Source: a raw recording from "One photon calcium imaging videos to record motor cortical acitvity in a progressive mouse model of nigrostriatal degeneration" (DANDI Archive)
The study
The authors image primary motor cortex (M1) repeatedly at several ages in freely moving MitoPark mice, which gradually lose nigrostriatal dopamine neurons, and in controls, during a reach-to-grasp task.

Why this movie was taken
It is one of many recordings collected to follow M1 activity as striatal dopamine declines; nobody chose it for its content. MitoPark mouse ncb1855, 14-week age point, sex not recorded. Excitatory neurons carry viral CaMKII-GCaMP6f (brighter when calcium rises as a neuron fires); listed as layer 5 intratelencephalic (IT) neurons. One-photon head-mounted microscope, side view through a prism lens, 20 Hz. Left: fluorescence with out-of-focus glow; any blood vessels look dark. Right: same field, dF/F minus its 25 px blur, zeroed at each pixel's 25th percentile, -0.3% (black) to +3.3% (white); active neurons are bright spots, but vessel edges can show with motion or width changes. Field-wide changes are removed on the right. Seven raw frames are averaged per frame (about 0.35 s), so brief events are blurred. Excerpt of 59.45 s near the end of the recording; no motion or bleaching correction. Reach times and scale not given; view may be rotated or mirrored.

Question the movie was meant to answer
Which M1 neurons are active, when and where, in a MitoPark mouse at this age?

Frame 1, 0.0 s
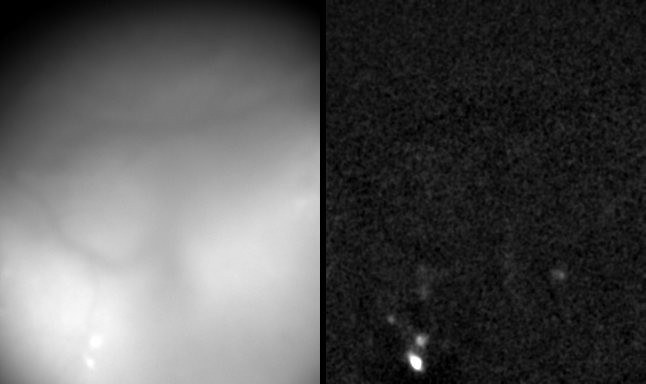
Excitatory neurons of primary motor cortex are being filmed through a prism. They are listed as layer 5 IT cells, which in general link the cortical areas of both hemispheres and project to striatum on both sides. When such a cell fires, calcium enters through voltage-gated channels and GCaMP6f brightens within tens to hundreds of milliseconds, then fades over several hundred milliseconds or more, so a spot reports recent spiking rather than single spikes. In MitoPark mice, dopamine neurons slowly fail, which is known to weaken dopamine's control of striatal circuits and, through basal ganglia and thalamus, probably alters the drive reaching M1. The recording asks which cells fire, and when, at 14 weeks.

Right now activity is sparse. One neuron is strongly above its own low baseline, with a less active neighbour beside it and a weaker one nearby; a fourth, faint cell is active well away from this group. The two strongest are also bright in the raw fluorescence, which fits high calcium but could partly reflect heavy expression. Dark branching bands are probably blood vessels. A diffuse glow near the group lies along one of the thin branches, so it is more likely a small vascular change than a dendrite. Most of the field shows no resolvable firing, though unlabelled or deeper cells would be missed, and one frame cannot link this activity to a reach.

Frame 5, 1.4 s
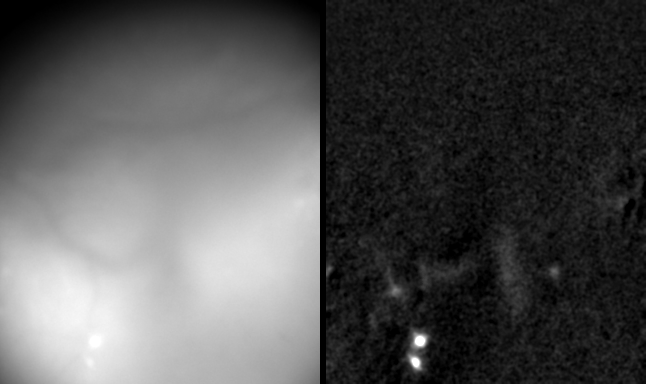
Activity is shifting between the two neighbouring neurons. The neuron that was weaker at the start climbs sharply by 0.7 s and stays high through 1.4 s, which suggests continued spiking rather than one brief burst. Its partner fades but remains well above baseline, as expected if its firing slows while GCaMP6f and calcium clear. Their opposite trends argue against a shared brightness change, but do not show that one inhibits the other.

The weak third cell loses its signal. Another neuron in the group flashes at 1.0 s and is almost gone by 1.4 s, as after a very short burst. By 1.4 s a faint new spot appears nearby with a thin process, possibly a neuron with calcium in its proximal dendrite; it needs to persist to be convincing.

From 0.7 s, broad bands follow the vessel borders while a bright-dark pair appears at a distant edge. The whole picture moves sideways at that moment, so the tissue has shifted under the lens. The shift then holds nearly steady, so it does not explain the later flashes.

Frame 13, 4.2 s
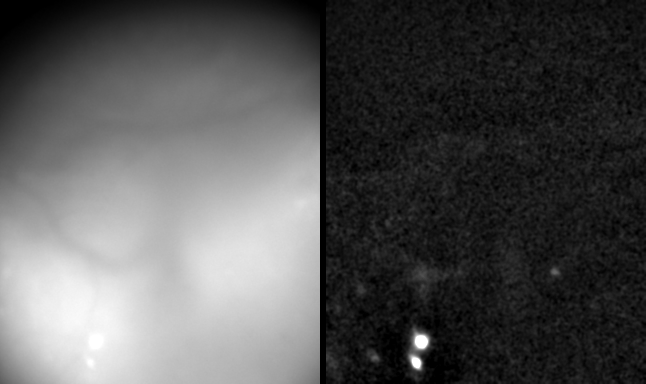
The neighbouring pair stays active for the whole interval, so its drive is sustained rather than a single burst. Both cells remain strongly above baseline for nearly 3 s, longer than GCaMP6f usually needs to fade after brief firing, so spiking probably continued or recurred. Display saturation hides finer changes. Just beyond the cell closer to the field edge, a separate lobe flares at 2.4 s and fades over about 2 s on its own course, so it is probably an adjoining third neuron firing one burst.

Two cells fire brief bursts that peak together at 3.5 s. One is the faint distant neuron, which rises by 3.1 s and is fading by 4.2 s, a different schedule from the pair. The other lies between the pair and the field edge and fades in place to 4.2 s with a time course like calcium clearance. The spot with a process at 1.4 s also fades in place within about 0.7 s, as after a short burst, though a single flash leaves its identity open.

The vessel bands fade by 4.2 s as the tissue moves back, while the pair remains bright, so displacement cannot explain the pair's activity.

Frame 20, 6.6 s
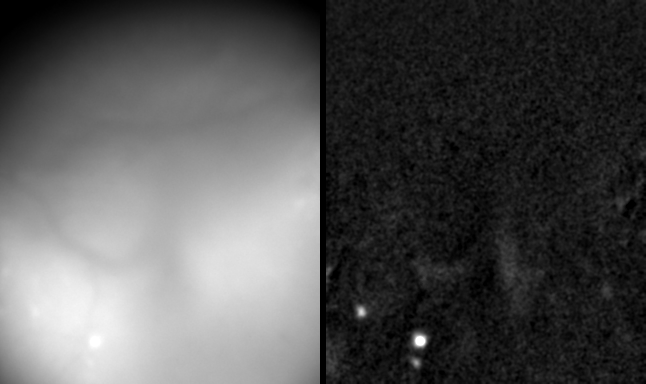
The pair's shared active period is breaking up. The cell nearer the field edge fades steadily from about 4.5 s and is only modestly above baseline by 6.6 s. This decline takes about 2 s, slower than GCaMP6f usually clears after a brief burst, so its spiking probably tapered off, although a heavy calcium load could also slow clearance. Its partner stays strongly active, but its bright area narrows, suggesting its calcium is falling too.

Three other cells fire briefly around them. The spot that peaked beside the pair at 3.5 s finishes fading in place by about 4.9 s. A different, elongated source nearby flashes at 5.2 s and decays over the next 0.7 s, as a short burst would. A third neuron in the same bright region is faint at 6.3 s and compact and bright at 6.6 s, with a matching spot in the raw fluorescence; that abrupt onset suggests a fresh burst. The distant neuron's transient is nearly gone by 4.9 s, consistent with brief firing.

The vessel-edge bands and distant bright-dark pair return by 5.6 s as the tissue shifts again, but neither follows the new cell's sharp rise.

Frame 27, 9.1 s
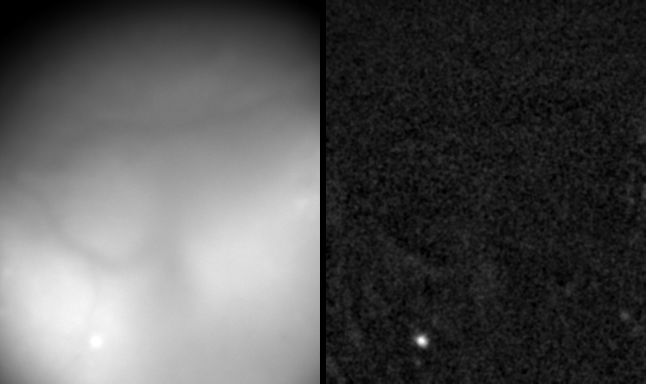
The group is falling quiet, leaving one neuron clearly active. The cell that fired at 6.6 s dims by 7.0 s and is barely visible by 7.3 s. Loss over well under a second is about what GCaMP6f shows after a short burst, supporting the earlier reading of brief firing. The cell nearer the field edge continues its slow decline and is almost at baseline by 9.1 s. Its former partner stays strongly active but narrows and dims, so its spiking has probably slowed without stopping; display saturation hid the start of this fall.

On the far side of the field, one spot brightens by 7.3 s and fades by 8.4 s, then another close by rises at 8.4 s and fades by 9.1 s. Each keeps its place through its own rise and fall, so they are probably two weakly active cells firing in turn. Near the 6.6 s cell, one spot also stays put from about 7.3 to 8.4 s, probably another brief burst, while fainter ones beside it are not secure.

The vessel-edge bands fade mainly after 7.7 s as the tissue shifts back, while the brightest neuron persists.

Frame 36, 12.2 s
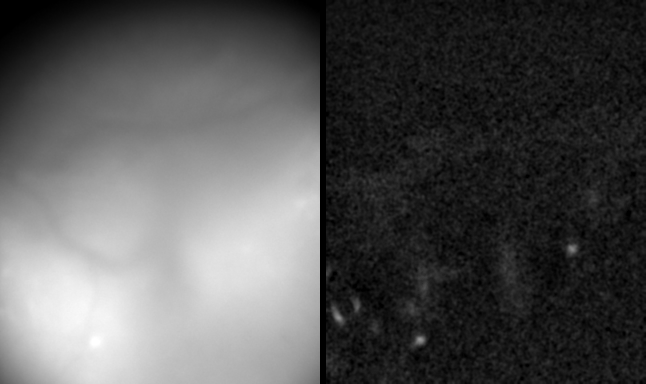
The last strongly active neuron is winding down while several others start to fire. The long-active cell dims steadily from 9.1 to 12.2 s. This is too slow for clearance after one burst, so its spiking has probably thinned out. Its decline runs through a period when the tissue barely moves, so displacement cannot explain it.

Near the field edge, three elongated sources switch on in turn. One rises steeply at 10.8 s and then fades over several seconds, and two beside it peak together at 11.5 s and are fading by 12.2 s. A sharp rise with a slower decay is the course of a calcium transient, the vessel bands are absent, and the picture is nearly still, so these are probably neurons rather than moving tissue or vessel edges. Their shared stretched outline probably comes from lens blur near the edge; lenses of this type are known to distort cells there [PMC12048154].

On the far side of the field, a compact spot appears at 11.9 s and brightens in place by 12.2 s, with a faint raw match, probably a neuron beginning a burst. Another cell there flashes briefly at about 10.8 s. The diffuse vessel bands return weakly at 12.2 s with a small tissue shift, after these onsets.

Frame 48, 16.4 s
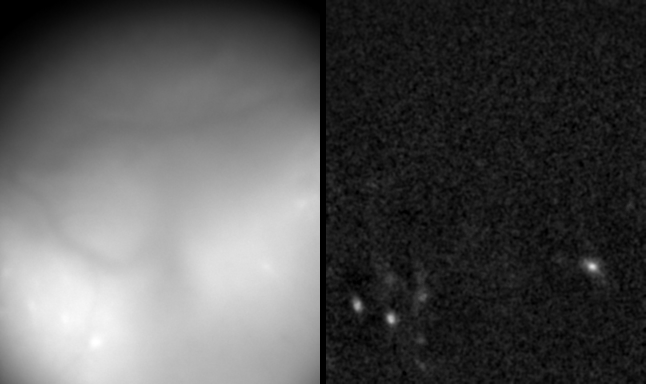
Activity passes to a new set of neurons. The far-side cell that began firing at 12.2 s is gone by 12.9 s, which supports a brief burst. The long-active neuron keeps dimming and is close to its low baseline by 16.4 s, yet stays bright in the raw fluorescence. Much of that raw brightness is therefore probably heavy indicator expression or steady background calcium.

Near the field edge, a compact spot flashes at 14.3 s, dips, then peaks at 15.4 s and is weaker but still bright at 16.4 s, so this neuron probably fires at least two bursts in about 2 s. It lies where one of the elongated sources flashed at 11.5 s, so the same cell was probably active then too.

Between 15.7 and 16.4 s, two more neurons rise sharply. The one across the field leads by about a frame, followed by one beside this group that occupies the site of the weak third cell at 0 s. Both have raw matches. The vessel bands are weak then, arguing against tissue shift. Their similar onset could reflect shared input, but one coincidence cannot establish it.

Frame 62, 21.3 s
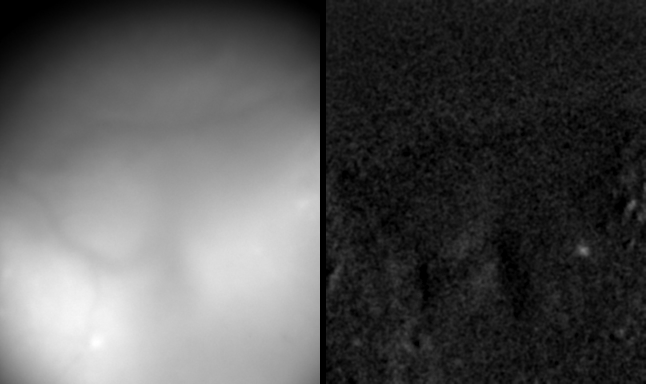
The local group reaches a peak, recruits two more neurons, then falls quiet. The two neighbours already active at 16.4 s brighten further to about 17 s, with clear raw matches, then fade over several seconds, one faster than the other. Declines this gradual suggest that spiking tapers off rather than stopping after one burst. The neuron across the field, which rose just before them, is already much fainter by 17.1 s, so any shared input at onset did not sustain their firing equally.

By 18.2 s two nearby cells join. One peaks at 18.5 s and fades by 19.6 s. The other stays weak until it flares at 19.2 s and then decays, so the group's activity is staggered. A cell near the far edge also flashes at 18.5 s. Nearly all signals are gone by 20.6 s, before the strong dark vessel bands appear at 21.3 s, so tissue shift alone is unlikely to explain the silence.

A bright-dark pair at the heavily labelled, long-active neuron around 19.2 to 19.6 s coincides with a small tissue shift and fits displacement better than renewed firing. At 21.3 s a compact spot appears near, but not on, the far-side site active at 12.2 s; it may be another neuron starting to fire, though movement makes this uncertain.

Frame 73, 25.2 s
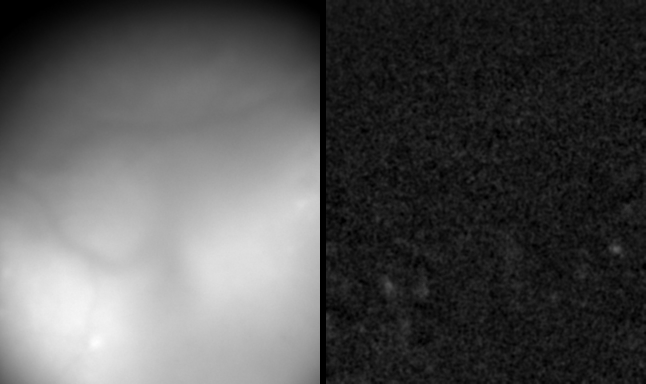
Activity is now sparse and brief, with single cells firing in turn rather than a group staying active. The far-side spot that was uncertain at 21.3 s brightens in place to 22.0 s and fades by about 23.1 s. A second source beside it, active at 21.7 to 22.4 s, sits on the site of the far-side cell that fired at 12.2 s, so that neuron is probably firing again next to a different cell. Keeping their places through the fluctuating vessel signal supports real neurons. Farther toward that edge, another compact spot appears at 23.4 to 23.8 s, dims at 24.1 to 24.5 s and returns by 24.8 to 25.2 s, suggesting separate short bursts.

On the opposite side, weak spots flash at 22.0 s, and a stronger compact one appears at 22.4 s and decays within about a second. A blurred streak at 23.8 s condenses into a compact spot at 24.1 s that is soon gone. The tissue barely moves between those two frames, so a brief burst is more likely than displacement, though the streak itself is unresolved. By 25.2 s two dim neighbouring spots appear there, one close to a 22.0 s site. The vessel bands are then nearly gone, which favours real calcium rises.

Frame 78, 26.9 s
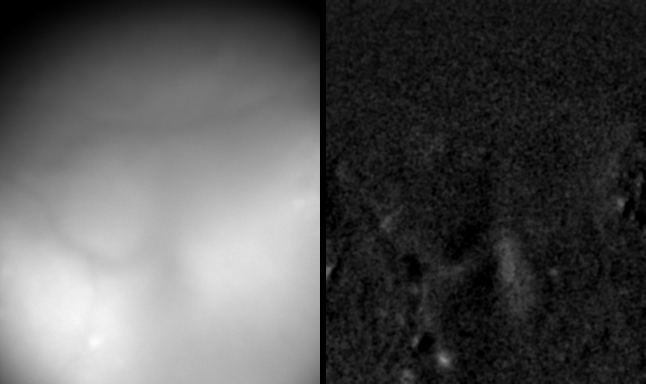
A local group of neurons switches on within about 0.7 s, so sparse single-cell firing gives way to clustered but staggered activity. Of the two dim neighbours at 25.2 s, one brightens at 25.5 s, supporting a real calcium rise, while the other blurs into a diffuse patch and is now doubtful. A second cell joins by 25.5 s and at least two more by 25.9 s. One of these peaks abruptly at 25.9 s and is faint by 26.6 s, as after a short burst, whereas another climbs to a peak at 26.6 s and is still bright at 26.9 s, suggesting repeated spiking. Shared input could recruit them together, but their unequal courses suggest different drive or excitability.

Across the field, the edge neuron fades by 25.9 s, fitting its short-burst pattern. At 26.6 s a cell flashes at the site of the distant neuron that fired at 3.5 s, probably the same cell after more than 20 s of little activity.

A dark patch at the heavily labelled neuron probably reflects displacement or calcium below its usual baseline. The broad vessel-linked bands at 26.9 s appear as the tissue shifts sideways, after the group had already become active.

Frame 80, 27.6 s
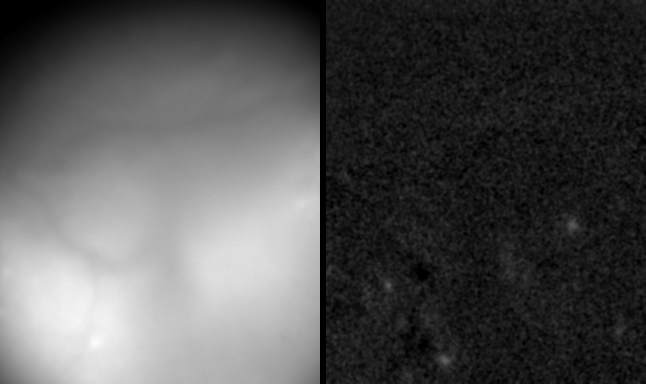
The clustered activity is winding down while a neuron across the field starts to fire. The cell that was still bright at 26.9 s dims in place through 27.3 and 27.6 s without disappearing, so its repeated spiking has probably slowed, leaving residual calcium and indicator signal. A weaker neighbour is almost gone by 27.3 s.

The new neuron appears across the field at 27.3 s and holds at similar strength at 27.6 s. It stays compact while the vessel-linked bands collapse, favouring a real calcium rise over tissue shift. Its onset as the group declines does not show that activity was passed between them. At 27.6 s a small spot also appears on the group's side of the field, possibly another brief burst, but one frame is not enough to be sure.

The dark patch at the heavily labelled neuron weakens along with the vessel bands, supporting displacement more than a drop in that cell's calcium.

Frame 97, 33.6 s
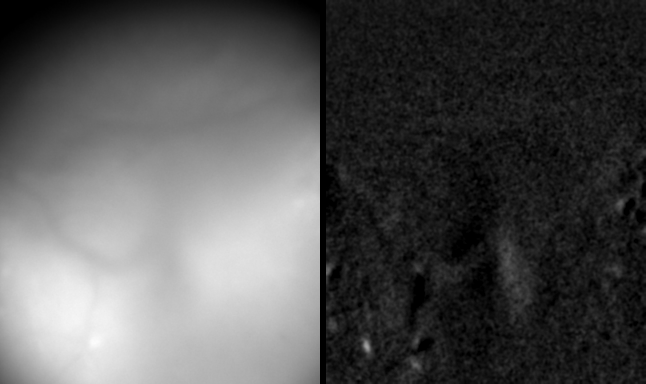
The network passes through its quietest stretch so far, while a small vessel changes. The neuron across the field dims from 28.0 s and is nearly gone by 29.0 s, and the winding-down group cell is no longer evident, fitting tapering bursts. A compact source brightens from 28.3 s, is strong from 28.7 s and fades by 30.8 s. It sits exactly where a thin branch leaves the larger vessel, with that branch darkened immediately below it. It outlasts the strong vessel bands, so it is not displacement alone; a vessel-width or red-cell change is more likely than a neuron. The small 27.6 s spot is faintly present again at 29.7 s, modest support for a real cell.

By 31.5 to 32.5 s hardly any cell fires; weak spots at different sites toward the far edge are at most isolated brief bursts. The dark patch on the vessel branch persists while the broad bands are absent, so a local change in vessel width or red-cell content fits it better than displacement.

By 33.2 s a strong, elongated spot appears near the opposite edge, with a similar strength at 33.6 s. It occupies the site of a cell that fired at 5.2 and 18.5 s, so it is probably that neuron starting another burst. The bands and the bright-dark pair at the heavily labelled neuron return with a tissue shift at the same time.

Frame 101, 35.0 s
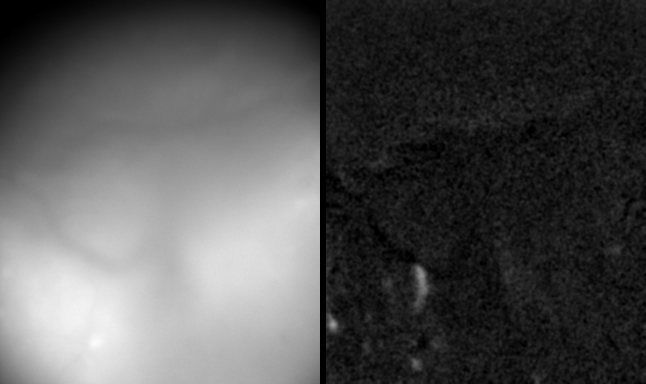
Neuronal firing remains sparse and brief, while the clearest change is vascular. The elongated spot from 33.6 s fades at 33.9 s and is lost by 34.3 s while the vessel bands stay strong, which favours a short neuronal burst over displacement. A cell at the field edge, seen at 33.9 s and then weaker among motion-like streaks, is bright at the same site at 35.0 s when the bands have collapsed, so it probably fires again.

The vessel branch switches from dark to bright, starting at its take-off by 33.9 s and reaching down into a full crescent one frame later, by 34.3 s. In the raw fluorescence the branch's dark line has faded there. Haemoglobin absorbs both excitation light and GCaMP emission (blood acts this way in mouse cortex [PMC12119086]), so less blood in the branch unmasks the glow behind it. The spread from the take-off down the branch within about a third of a second suits a stretch with few red cells moving in, although constriction remains possible. The crescent outlasts the shift and follows the vessel, making a dendrite less likely. The 28.7 s source at this branch point fits the same kind of change on a smaller scale.

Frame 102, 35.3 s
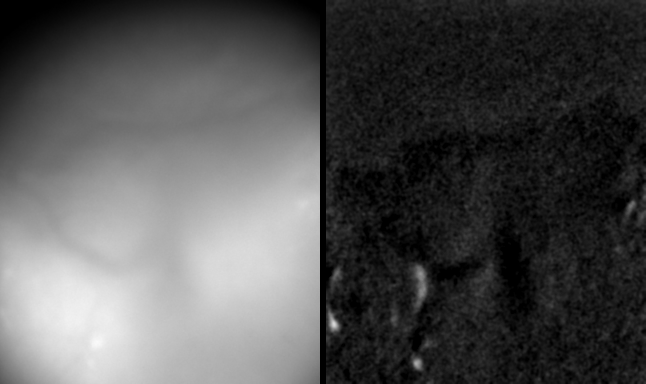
The tissue swings back the opposite way within one frame, while the local vascular change and a few neuronal signals carry on through it. Bands along the larger vessels reappear, but now dark where the previous shift had made them bright, as expected when displacement reverses; streaks at both field edges come with it. The crescent on the vessel branch keeps its place, length and most of its brightness through the reversal, so displacement did not make it. A locally narrowed vessel or a stretch with few red cells remains the better explanation, though its cause is unknown.

The edge cell stays bright at its site, consistent with the renewed firing suggested at 35.0 s, but it now stretches into a tail with a separate arc nearby. The arc appears with this direction of shift and fits moving tissue better than a dendrite filling with calcium. A compact source beside the heavily labelled neuron, already visible while the bands were weak, brightens in place with a faint raw match. It lies at the site of that cell's strongly active partner from the first seconds, which has been quiet since about 9 s, so that neuron is probably starting a new burst. The dark patch on its bright neighbour lengthens too, so displacement may inflate the rise.

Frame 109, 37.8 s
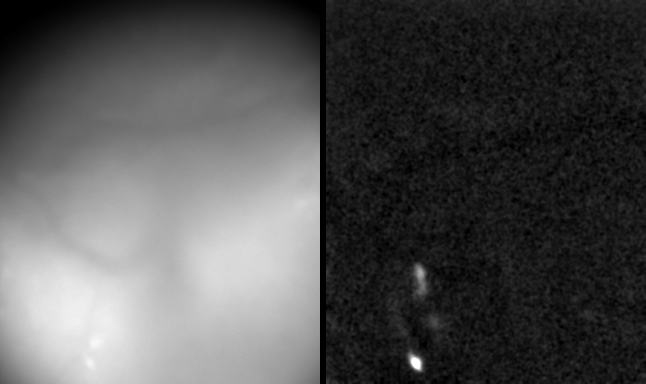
One neuron beside the heavily labelled cell fires a strong new burst as most other activity stops. Its signal weakens from 35.3 to 36.4 s, then rises sharply by 37.1 s and stays near the display limit through 37.8 s, with a clear raw match. The vessel bands have almost gone by then, so displacement cannot explain it; spiking probably continued or recurred.

Across the field, another neuron emerges at about 36.0 s, holds through 37.1 s and is lost by 37.8 s, as after a short burst. The edge cell fades over about 1 s, and its tail and arc fade with the bands, supporting movement as their cause.

The vascular crescent retracts from its lower end and turns patchy while its branch-point end stays bright. Red cells may be refilling that stretch, or the vessel may be widening again. A diffuse spot beside this branch at 37.1 s is already fading, so it could be an out-of-focus neuron or a vessel edge.

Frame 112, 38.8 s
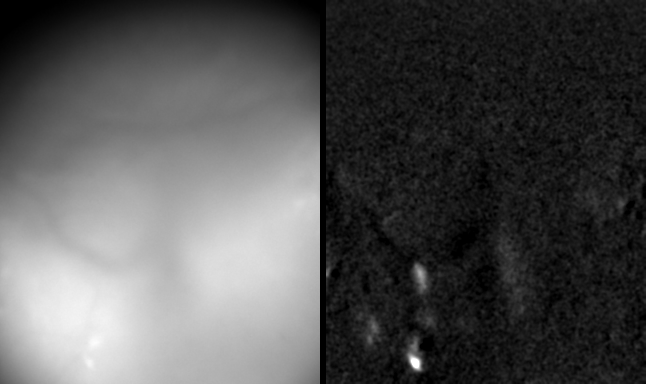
The neuron beside the heavily labelled cell keeps a high calcium load for another second, longer than GCaMP6f usually holds after one brief burst, so it probably kept spiking. Its signal dips at 38.5 s and recovers by 38.8 s, which suggests a new burst rather than the start of a decline. The bright-dark pair at the heavily labelled cell returns from 38.1 s along with diffuse bands beside the large vessel, so displacement explains that pair better than new firing.

The vascular signal near the branch point has stopped retracting: a short segment stays bright and in place, briefly dividing in two at 38.5 s. Part of the vessel therefore probably remains narrowed or poor in red cells. The diffuse spot beside it keeps its place but is weaker than at 37.1 s and is faint by 38.8 s, as an out-of-focus neuron's transient would be, though its source remains uncertain.

A paired patch appears nearer the field edge at 38.8 s. It could be one or two neurons starting to fire, but the vessel bands are strengthening and one frame cannot exclude movement. A weak far-side spot changes position and fades, so it is not a secure cell.

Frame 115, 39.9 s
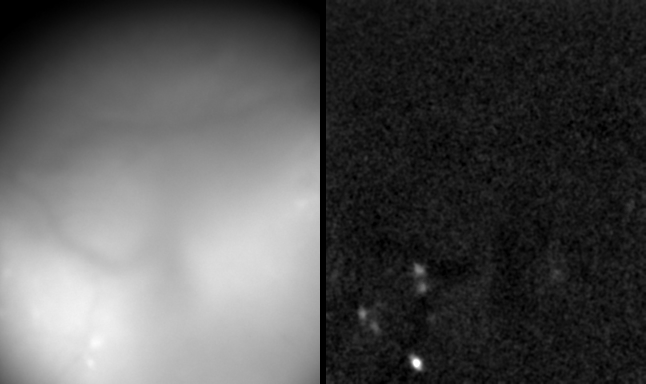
A neuron near the field edge fires a short, strong burst beside a more weakly active neighbour. The neighbour lies where the patch appeared at 38.8 s, while the stronger cell flares next to it by 39.2 s with a clear raw match, at the site of the cell that burst at 6.6 s and therefore probably the same neuron. Both outlast the vessel bands, which collapse by 39.5 s, so displacement cannot explain them. The stronger cell loses most of its signal by 39.9 s, about the pace of GCaMP6f clearance after a burst. A small lobe beneath the neighbour vanishes with the bands and was probably movement.

The neuron beside the heavily labelled cell peaks again at 39.2 s and dips by 39.9 s while staying far above baseline. With the earlier dip and recovery, this fits repeated bursts, so the dip need not mark the end of firing. The bright-dark pair next to it fades after the bands collapse, again fitting displacement.

The vascular segment dims and divides into two compact spots by 39.9 s. Both lie on the branch's own course, so uneven refilling by red cells fits better than two neurons, though neurons overlying the vessel are not excluded. The diffuse spot nearby is almost gone, and its source remains unresolved.

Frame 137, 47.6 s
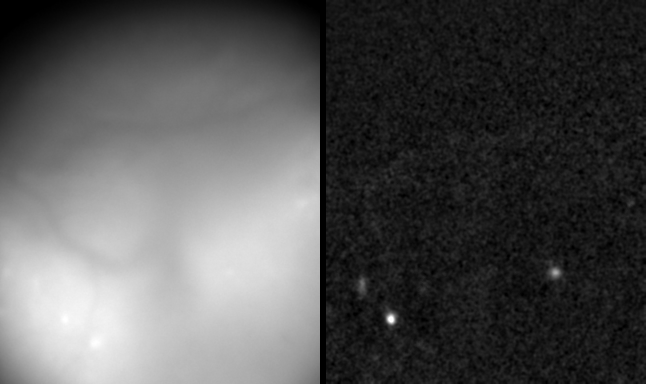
Several neurons fire in separate bursts while the earlier strong cell winds down. The repeat burster, beside the pair that fired at 39.9 s, is bright at 41.3 s, faint at 42.3 s, undetectable by 43.7 s, rises again from 46.5 s and peaks at 47.2 s, in place with clear raw matches. It is at the site of a cell that was active at 0 s and 16.8 s. Across the field, the distant neuron from the first seconds flashes at 40.2 s and 43.4 s, peaks at 45.8 s, dips by 46.9 s and rises again at 47.6 s, so it too fires repeatedly rather than steadily. Two stretched sources appear near the field edge. One is active from about 42 to 45 s. The other starts at 44.1 s, peaks at 46.9 s and remains visible at 47.6 s; it brightens while the tissue stays nearly still, which favours neurons.

The cell beside the heavily labelled neuron peaks once more near 41 s, then winds down and is almost gone by 45.1 s, as expected if spiking stops and calcium clears.

The two spots on the vessel branch are replaced by a dark patch, strongest around 42.3 to 43.7 s and gone by 46.2 s. Renewed darkness along the branch fits red-cell refilling or widening.

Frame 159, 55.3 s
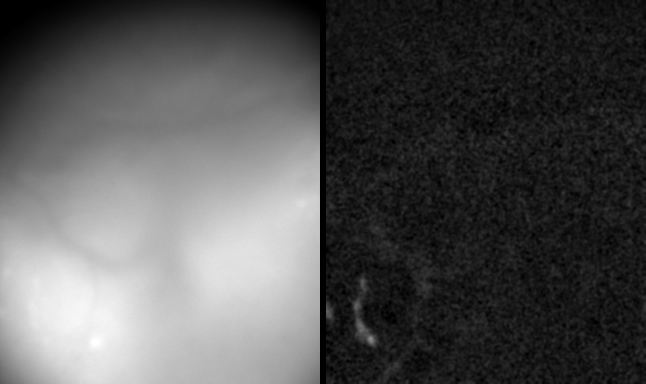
A cluster of neurons near the field edge becomes the main site of activity, then declines. The strongest is a cell cut off by the edge: it starts at 48.3 s, is near the display limit from 49.0 to 51.4 s, then decays smoothly over several seconds, as expected if spiking tapers and calcium clears. Beside it, the elongated source separates into two lobes that rise and fall independently. One peaks at 50.0 s and again near 53.9 s, the other at 50.8 s, so they are probably two adjoining neurons; the first sits on the cell active around 15 to 17 s. At 55.3 s these lobes join a brief arc that also runs through two nearby sites that flashed separately at 22.4 and 24.1 s. The picture is almost still throughout and no dark vessel follows the arc, so near-simultaneous firing of neighbouring blurred cells, or a shared process, fits better than tissue shift.

The repeat burster is faint by 49.0 s and almost gone by 50.0 s. Another cell bursts at 47.9 s and fades by about 49.3 s, at the site that fired at 3.5 s. The neuron across the field weakens at 49.0 s, recovers in bursts at 50.8 and 52.8 s and is lost by 55.3 s.

Diffuse brightening also returns along the vessel branch. A compact source just beside it flashes at 49.3 s and is active again from 50.8 to about 52.5 s, longer than a single flash, so it is probably a neuron.

